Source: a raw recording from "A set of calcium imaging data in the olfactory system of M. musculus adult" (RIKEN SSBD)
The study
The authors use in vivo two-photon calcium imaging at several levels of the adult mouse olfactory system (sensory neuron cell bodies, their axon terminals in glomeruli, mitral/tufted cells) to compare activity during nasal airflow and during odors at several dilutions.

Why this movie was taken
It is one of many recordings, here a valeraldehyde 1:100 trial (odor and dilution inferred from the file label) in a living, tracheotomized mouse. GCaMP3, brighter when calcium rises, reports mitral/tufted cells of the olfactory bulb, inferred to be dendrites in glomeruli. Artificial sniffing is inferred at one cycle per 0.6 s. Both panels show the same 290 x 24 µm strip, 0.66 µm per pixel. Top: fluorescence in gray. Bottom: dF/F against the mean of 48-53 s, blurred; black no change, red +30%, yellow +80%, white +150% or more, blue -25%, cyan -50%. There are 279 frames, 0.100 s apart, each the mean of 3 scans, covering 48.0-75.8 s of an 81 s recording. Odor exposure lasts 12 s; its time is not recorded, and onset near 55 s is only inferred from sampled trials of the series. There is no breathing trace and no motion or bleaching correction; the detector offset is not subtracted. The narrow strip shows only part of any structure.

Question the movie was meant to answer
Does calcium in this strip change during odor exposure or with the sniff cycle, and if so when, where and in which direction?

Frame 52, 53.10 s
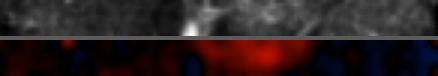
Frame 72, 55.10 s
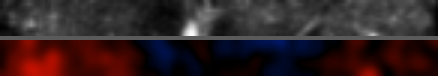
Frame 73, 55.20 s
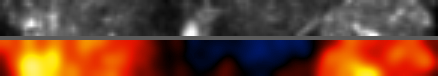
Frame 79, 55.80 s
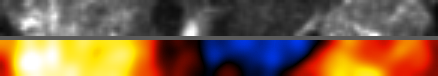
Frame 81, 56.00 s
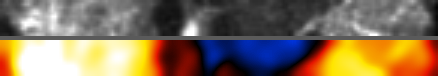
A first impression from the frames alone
Odor-driven and airflow-driven glomeruli peak at different sniff phases, and the suppressed patch keeps its own phase. From the times in the notes, folded on 0.60 s: central peaks at 53.1, 54.9, 67.5 and 71.7 s fall at about 0.3 s into the cycle. Far-end peaks at 56.5, 57.1, 57.7, 60.7, 62.5, 63.1 and 66.7 s fall at about 0.1 s. Odor-driven tufts therefore lead by roughly 0.2 s, a third of a cycle. The weak central peaks during odor (57.9 and 62.7 s) keep the central phase, which argues against light spilling from the far end. Inference: odor and airflow may engage sensory neurons at different moments of the sniff, or strong drive may reach threshold sooner. The first far-end peaks (55.4 and 55.9-56.0 s) come up to one frame later in phase, so an early phase advance is possible but near the sampling limit.

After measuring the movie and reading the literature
Smell-driven patches peak earlier each sniff
In four repeat recordings of one spot in a mouse's smell center, two patches switched on by an odor brightened about 0.07-0.16 s earlier in each 0.6 s sniff than a patch between them that already pulsed before the odor; why is untested.

First, what could not be tested. There is no sniff trace, no-odor trial or dilution series, and all four recordings are repeats of one field with one odor. The cause of the timing difference is therefore open.

What is seen: the strip holds three patches, probably glomeruli. The central one brightens and dims with each sniff before odor; valeraldehyde dims it and lights two flanks, which ripple at the same rhythm. With all patches in the same frames, the central patch lags the left by 131-160 ms and the right by 69-98 ms in 4 of 4 trials. The nearest central peak came later for 206 of 209 flank peaks. Rising edges and troughs agree in sign. This is about a quarter and a sixth of a cycle, less than the third claimed; folding on 0.600 s instead of the fitted 0.597 s or so inflates comparisons across time.

The central ripple falls to 0.35-0.51 of its size during odor while its phase stays within about 40 ms, direction undetermined. Averaging three scans delays every patch equally and cannot make the lag. Motion is at most 0.06 µm. Static saturation shifts nothing, and spilled light would shrink the gap, though the spill fraction was assumed.

What speaks against a simple reading: the lag is not constant. It grows through the odor in 4 of 4 trials, perhaps from early spill. Central halves differ by up to 45 ms. The left patch's faint pre-odor ripple, above all other tested frequencies in 4 of 4, already leads by 90-158 ms. That weakens the contrast of odor against airflow, unless residual odor drives it. Its post-odor ripple leads by 199-271 ms, which weakens the opposite idea of one fixed phase per glomerulus. 'Strong drive fires sooner' is unlikely: the right flank ripples no more strongly than the central patch did, and peak phase is unrelated to peak height in 12 of 12 patch-trials. A dilution series would decide.

The result is ordinary for this field. The nearest paper opened, PMC6397951, finds glomerulus-specific odor latencies spread over about 150 ms; PMC6597857 finds diverse inhalation-linked timing in mitral/tufted cells; PMC6882960 describes odor attenuating a respiratory rhythm. Left as new is the simultaneous comparison with a suppressed, already sniff-locked neighbor, in one field. The probable source, Iwata et al. 2017, has odor phase coding in its title but could not be opened, so even this may be published.

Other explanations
1. Stronger drive reaches threshold sooner: about 12%. For: the stronger left flank leads more than the right. Against: the right flank's odor ripple is no larger than the central pre-odor ripple in 4 of 4 (0.0183 vs 0.0212; 0.0093 vs 0.0133; 0.0100 vs 0.0115; 0.0148 vs 0.0149) yet leads it; peak phase does not correlate with peak height in any of 12 patch-trials (p 0.21-0.88); the left's weak post-odor ripple leads more, not less. The deciding test, a dilution series, could not be run.
2. GCaMP3 saturation or kinetics: about 8%. A static nonlinearity moves phase 0 ms; a pure decay-time difference would need about 0.5-1.1 s. Calcium-dependent kinetics could still move tens of ms.
3. Spill of light from the flanks as the whole cause of the odor-time central ripple: about 3%. Spill pulls phases together; removing an assumed 5-15% raises the lag to 154-216 ms. The spill fraction is assumed, not measured. Spill may explain the shorter early lag.
4. Central odor-time ripple is rhythmic inhibition from the flanks: about 7%. It keeps the pre-odor phase within about 40 ms, but synaptic and indicator delays are unknown.
5. Scan timing, motion, period or data handling: about 2%. Every region is in the same averaged frames and scan lines, so 3-scan averaging delays all alike and cannot create a lag; fixed contrast, gamma (undone) and light smoothing act within frames. Averaging limits precision of single peaks. The excerpt (48-75.8 s) limits baseline, not simultaneous lags. The detector offset affects fractional amplitudes, not phase.
6. Residual odor in the line explains the left's pre- and post-odor ripples: not excluded, no test available.

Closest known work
NEAREST OPENED: PMC6397951 (Homma 2019). Odor-evoked onset latencies of juxtaglomerular cells span about 150 ms and are glomerulus-specific; it also says odor can raise, lower or phase-shift their firing. Same: glomerulus-specific timing of similar size. Differs: interneurons, odor onsets, no simultaneous comparison with a patch already sniff-locked in air. Left as new against it: only that comparison, in one field. 
PMC6597857 (opened; Short and Wachowiak 2019): artificial inhalation and two-photon imaging give diverse mitral/tufted latencies; clean-air responses too rare to compare. 
PMC7378796 (opened): sniff-locking of sensory and projection neurons; says Iwata 2017 described a phase advance with higher artificial airflow frequency. 
PMC13116878 (opened): cites Iwata for airflow responses in about 50% of glomeruli at input and 80% at mitral dendrites. 
PMC6882960 (opened): introduction says odor amplifies or attenuates a mitral cell's respiratory rhythm, like the suppressed patch here. 
PMC5179112 (opened): optogenetic sensory input is gated to outside respiration-locked firing and shifts activity across the cycle. 
PMC3027679 (opened): some rat mitral/tufted cells follow applied nasal airflow. 
PMC12236928 (opened): output of early-activated glomeruli is excited, of later ones mostly inhibited. 
PMC3610170 (opened): search terms not found in its text. 
Iwata 2017 (no PMC id found, not opened): probably the same data.

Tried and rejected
Exact 0.600 s period: the fit is about 0.597 s, which changes cross-window offsets by about 40-60 ms. Motion, static saturation and spill as sole causes: rejected. Phase versus peak height: no relation in 12 patch-trials. An earlier paired-peak count used a search window favoring later central peaks; it was replaced by an unbiased nearest-peak count. Right-flank phase before and after odor: not above other frequencies, so unused. Pre-odor left B: less reliable than left A (1-2 of 48 frequencies stronger in two trials; block lags -26 to 208 ms in movie 29). Onset: in movie 26 both flanks rise within a frame or two of each other at 55.1-55.3 s.

